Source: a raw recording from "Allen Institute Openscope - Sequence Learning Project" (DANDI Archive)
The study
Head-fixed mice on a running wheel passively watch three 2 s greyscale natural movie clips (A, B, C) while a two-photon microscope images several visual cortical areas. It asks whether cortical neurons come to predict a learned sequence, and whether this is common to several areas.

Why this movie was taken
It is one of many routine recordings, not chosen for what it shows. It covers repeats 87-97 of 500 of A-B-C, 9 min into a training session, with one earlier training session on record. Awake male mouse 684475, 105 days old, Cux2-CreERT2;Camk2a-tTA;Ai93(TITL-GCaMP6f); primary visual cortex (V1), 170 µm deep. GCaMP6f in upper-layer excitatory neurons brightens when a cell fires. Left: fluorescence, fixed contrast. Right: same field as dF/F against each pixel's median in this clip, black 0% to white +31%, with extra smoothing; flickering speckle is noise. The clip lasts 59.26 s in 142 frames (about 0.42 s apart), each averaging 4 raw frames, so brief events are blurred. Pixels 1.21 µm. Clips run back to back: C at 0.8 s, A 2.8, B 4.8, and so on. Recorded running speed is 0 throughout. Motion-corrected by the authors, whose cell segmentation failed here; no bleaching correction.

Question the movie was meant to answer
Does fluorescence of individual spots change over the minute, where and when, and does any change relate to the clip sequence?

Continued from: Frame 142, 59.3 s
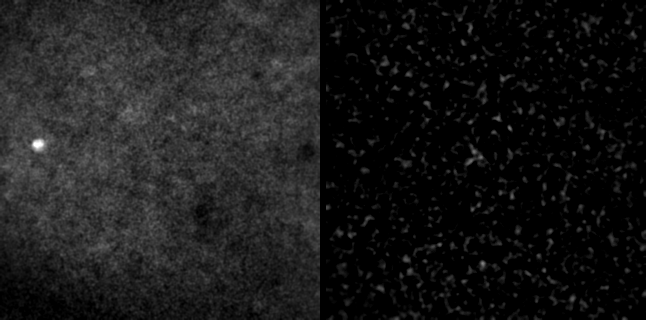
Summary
Layer 2/3 of this awake, still mouse's V1 works sparsely. Most excitatory neurons stay near baseline while a few fire brief bursts. Spikes admit calcium, GCaMP6f brightens, and clearance returns most cells to noise within one to three frames.

Different neurons took turns through the sequence, several of them repeatedly. One left of centre fired near the B-to-C switch at 0.8, 6.7, 12.6, 18.9, 24.8, 30.7, 42.9, 48.8 and 54.6 s. One above and right of centre fired in early C at 1.3, 7.6, 19.8, 25.6, 31.5, 37.4 and 55.5 s. A left-margin neuron fired about a second into C or later at 2.1, 14.3, 20.2, 31.9, 38.2 and 55.9 s but skipped other C clips. A neuron below and right of the constantly bright spot rose 0.7-1.1 s into A at 3.8, 9.7, 16.0, 27.7, 33.6, 45.8 and 51.7 s, and a far-right source was active mainly in later A (4.6, 27.7-28.6, 34.5, 39.5-40.8, 46.7 and 51.7 s). Others, such as the upper-left cell in B at 6.3-6.7 s, responded strongly only once. Diffuse haze rose and fell by about 2% with the clips. The constantly bright spot showed little calcium-like change.

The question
Yes for change and for a link to the clips; prediction is not shown. Individual spots clearly brighten, usually for under a second, scattered across the field. The strongest link is the left-of-centre neuron, with clear responses at nine of ten B-to-C switches, missing only 36.9 s. It is silent in mid-B and peaks when haze is low, so chance or general brightening is unlikely. The early-C neuron and the first A neuron each respond at one phase of their clip in seven of ten presentations, some weakly; the left-margin neuron in six of ten.

This movie alone cannot show prediction, because clip order never changes and each frame blurs late-B drive into C onset. A recording from the same mouse four days later, with random order, helps. What appears to be the same left-of-centre neuron, matched by position, fires there in five of eight complete B clips, starting 1.7-1.9 s into B whether C, A or grey follows, and at no other time. That favours drive by the end of B over a learned expectation of C. In a session three days earlier, cells at the early-C and left-margin positions also fired at these phases of C.

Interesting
1. Haze follows the clips: about 2% up in mid-B, 1% up in mid-C, slightly up at the start of A and about 2% down at its end. The same mid-B rise and late-A fall recur in the earlier session, and the random-order session repeats the B rise without one on grey. The swing is larger where tissue is brighter, whereas leaked screen light should add equally everywhere, so neuropil activity is the likelier cause. Visually driven neuropil is known in mouse V1 (PMC5519560). I am fairly sure of the rhythm and moderately sure of the cause; recording with the laser blocked would settle it.

2. Neighbours differ in when they fire. The early-C neuron has one neighbour about 10 µm away that fires in early A (57.2 s) and another about 23 µm away that fires in late A (22.3 s). They are probably three cells with different feature preferences, as expected from the mixed tuning of mouse V1 (PMC5078743). Confidence is moderate. Segmentation with neuropil subtraction, averaged over all 500 repeats, would test it.

3. The left-margin neuron skips some C clips, and a far-right soma rose with it at 2.1, 20.2, 31.9-32.4 and weakly 38.2 s, but not at 14.3 or 55.9 s. Responses with stable timing and variable gain are known for movies in mouse V1 (PMC8397750). Shared input or fluctuating excitability could gate both cells. Confidence is low to moderate; trial-by-trial noise correlations, with pupil size as an arousal measure, would separate coupling from common visual drive.

